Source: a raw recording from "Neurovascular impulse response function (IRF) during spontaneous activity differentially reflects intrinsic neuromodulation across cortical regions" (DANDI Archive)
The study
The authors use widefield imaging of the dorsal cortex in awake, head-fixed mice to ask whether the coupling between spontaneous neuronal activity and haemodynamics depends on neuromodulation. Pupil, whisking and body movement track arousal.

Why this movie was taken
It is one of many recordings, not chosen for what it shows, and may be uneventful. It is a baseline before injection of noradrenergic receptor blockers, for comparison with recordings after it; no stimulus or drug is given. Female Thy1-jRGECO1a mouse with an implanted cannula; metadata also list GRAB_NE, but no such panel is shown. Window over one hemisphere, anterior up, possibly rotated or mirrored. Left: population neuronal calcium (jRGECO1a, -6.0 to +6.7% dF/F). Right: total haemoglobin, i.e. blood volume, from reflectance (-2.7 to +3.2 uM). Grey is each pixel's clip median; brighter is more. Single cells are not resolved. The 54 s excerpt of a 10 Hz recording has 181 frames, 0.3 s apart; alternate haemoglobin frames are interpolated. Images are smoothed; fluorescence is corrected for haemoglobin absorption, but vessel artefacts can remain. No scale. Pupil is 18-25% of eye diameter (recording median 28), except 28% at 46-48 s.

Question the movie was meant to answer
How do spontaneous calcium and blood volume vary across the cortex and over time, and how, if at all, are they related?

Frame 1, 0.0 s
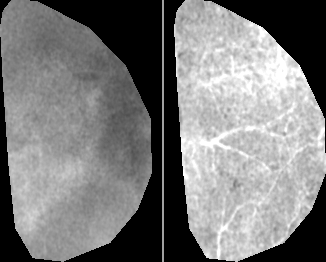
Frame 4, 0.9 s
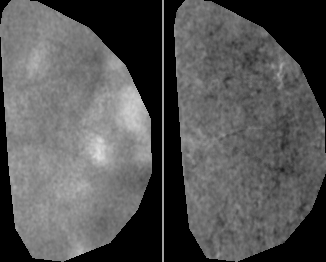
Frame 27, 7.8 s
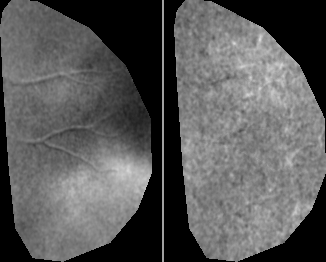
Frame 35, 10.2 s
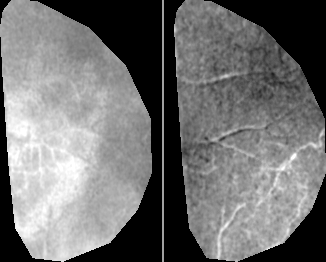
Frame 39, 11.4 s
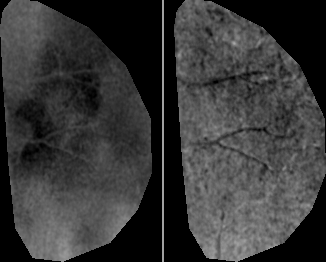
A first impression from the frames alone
Shared blood-volume swing is too fast and memoryless for arteriolar control. Seen and measured in the summary: about 86% of regional blood-volume variance is shared, and the shared level keeps almost no memory over 0.6 s (0.11), with reversals of 1-2 uM between samples. Established: neurally evoked arteriolar dilation develops over about a second. Inference: undersampled cardiac or respiratory pulsation, intracranial pressure or movement contributes. In a clip of the same mouse after adrenergic blockade the shared swing was slow (0.82), so adrenergic tone, movement or breathing may alter this fast component. The groups are single clips.

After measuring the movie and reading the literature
Fast cortex-wide blood-volume swing is probably ordinary
In 5 of 5 undrugged clips from three awake mice, blood volume over the exposed cortex rises and falls together within seconds; this is not shown to be too fast for arteries, and folded-down breathing could not be ruled out because breathing was not available.

The cause cannot be settled here: breathing, heartbeat and the original 10 Hz haemoglobin maps were not available. What can be said is what the swing looks like and which explanations it weakens.

Blood volume over the whole hemisphere rises and falls together, and its level 0.6 s later is almost unpredictable: 92% of regional variance is shared, autocorrelation is 0.12 and range 4.3 uM. Interpolated frames were excluded; saturation and extreme samples do not produce it. The swing recurs in 5 of 5 undrugged clips from three mice, with this one the extreme (the others 0.34-0.46).

It is not structureless. In 5 of 5 undrugged clips power above 0.65 Hz is 6-11 fold below that at 0.2-0.55 Hz. As sampled, periods are seconds, which do not by themselves exceed arteriolar speed (inference).

In mouse 302, 2 of 2 baseline clips place the highest gain on a laterally entering vessel tree that also swells slowly after blockade, even without motion-edge pixels. I infer from shape that it is arterial. Brain displacement does not track the swing in those clips. Against an artery-first account, surrounding tissue leads the tree by up to 0.1 s, and most tissue takes part almost equally. Calcium precedes blood in 2 of 5 undrugged clips, follows it in 2, and is unrelated in 1, so neuronal drive is not shown.

Excerpting could have contributed. Keeping every sixth frame folds breathing at 2-3 Hz, which is known in the global signal of awake mice (PMC4922613), into this band, and vessel motion in this mouse is visibly folded. Simulated breathing reproduces the fall-off only at steady rates near 1.9-2.1 or 2.9-3.1 Hz, and rarely when the rate wanders. That makes breathing alone less likely in all five clips, not excluded. The calcium-channel check failed in this movie. Averaging over pixels cannot create a shared swing from independent noise, but a lamp change common to all pixels could; the masked surround prevents that test.

In the one blockade clip, from the same mouse, 0.3-0.55 Hz variance was 8-17 fold lower and variance below 0.1 Hz 14-21 fold higher. The animal was nearly still with a 5% pupil, and large slow swings are known in sleep (PMC7758068), so drug and state are inseparable.

The reader's observation and caution about undersampling hold. 'Too fast and memoryless for arteriolar control' is not supported. Only the source abstract was readable, and it does not report this.

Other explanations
1) Aliased breathing or intracranial-pressure pulsation dominates (about 0.3). For: a published global component in awake mice has a 2-3 Hz respiratory peak (PMC4922613); vessel motion in 302 at 3.33 Hz sampling peaks at 1.33-1.39 Hz and appears at 0.31 Hz in haemoglobin; the narrow 0.62 Hz line in the blockade clip may be breathing. Simulated steady breathing (0.1 Hz jitter) at 1.9, 2.1, 2.9 or 3.1 Hz passes the observed high-frequency fall-off, and at 1.9 or 3.1 Hz also the 0.1-0.3 Hz share, but then gives autocorrelation 0.60, not 0.12. Against: at 2.3-2.7 Hz, 0% passes; with 0.4 Hz jitter 0-10% passes. The simulation assumes a constant-amplitude single rhythm. 
2) Aliased heartbeat (0.03). PMC8802326 gives 0.02-0.1% reflectance peak to peak, about 0.1-0.7 uM using PMC7758068's -2.4% = 16.8 uM, against a 4.3 uM range (inference). 
3) Lamp or camera noise (0.04). Outside-brain pixels are masked, so the refuting test cannot be run. Gain varies with vessels and mid-band variance is 8-17 times lower in the same mouse's blockade clip, but the large uniform part is what lamp noise would give. 
4) Movement acting through physiology. In 2 s bins body movement correlates with blood level in 853 (0.47, p 0.013) and with level 2 s later in 828 (-0.41, p 0.038; 827 -0.34, p 0.089), uncorrected; with fast variance across six clips rho 0.49, p 0.33. Not excluded; it overlaps with the main reading. 
5) Adrenergic or Mayer-like control removed by blockade (0.06): drug, near-immobility (0.9 vs about 3-5 mV) and a 5% pupil are confounded in one clip.

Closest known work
Nearest: PMC4922613 (opened). Same: large global blood-volume fluctuations shared across awake mouse cortex, with a 2-3 Hz respiratory peak. Left as new here: only that the global swing looks nearly memoryless at 0.6 s sampling and was slow in one blockade clip of one mouse. PMC7758068 (opened): blood-volume swings 2-5 fold larger than sensory responses in sleep, 0.1 Hz power higher; same direction as the blockade clip, but sleep, not drug. PMC8802326 (opened): fidgeting drives spontaneous haemodynamics; heartbeat aliasing and its small size. PMC11177117 (opened): a widefield system with the same 525/625 nm reflectance; passages searched gave no treatment of aliasing. PMC12516802 (opened): review citing norepinephrine and blood volume (Bekar 2012, not opened). PMC4517464 (opened): fast arterial activation in evoked responses.

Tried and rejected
Could not be run: spectra at 10 Hz, breathing or ECG, outside-brain noise, several blocked animals matched for movement. Calcium-channel blood proxy at 3.33 Hz: in the main movie it barely predicts the swing (held-out r 0.18), has autocorrelation -0.04 at 0.3 s and about half its power above 0.83 Hz; too weak to decide, and if trusted would favour faster content. In the other undrugged clips (r 0.29-0.47) it has autocorrelation 0.51-0.71 at 0.3 s and 10-25% of power above 0.83 Hz, but may contain calcium or motion. As 3.33 Hz is twice 1.67 Hz, breathing near 2.9 Hz folds to 0.44 Hz in both channels, where motion in mouse 307 peaks. In 853, 858 and 909 the motion component has weak but significant lagged correlation with the swing (max 0.26-0.32), so motion is not wholly excluded there. Dropping extremes leaves autocorrelation 0.07; halves give -0.02 and 0.22. Corrected from my first version: the fall-off is 6-11 fold, not tenfold in every clip, and the vessel lag, calcium-lag counts and body-movement correlations against the reading are now stated. Searches for mouse Mayer waves and prazosin found no direct test.

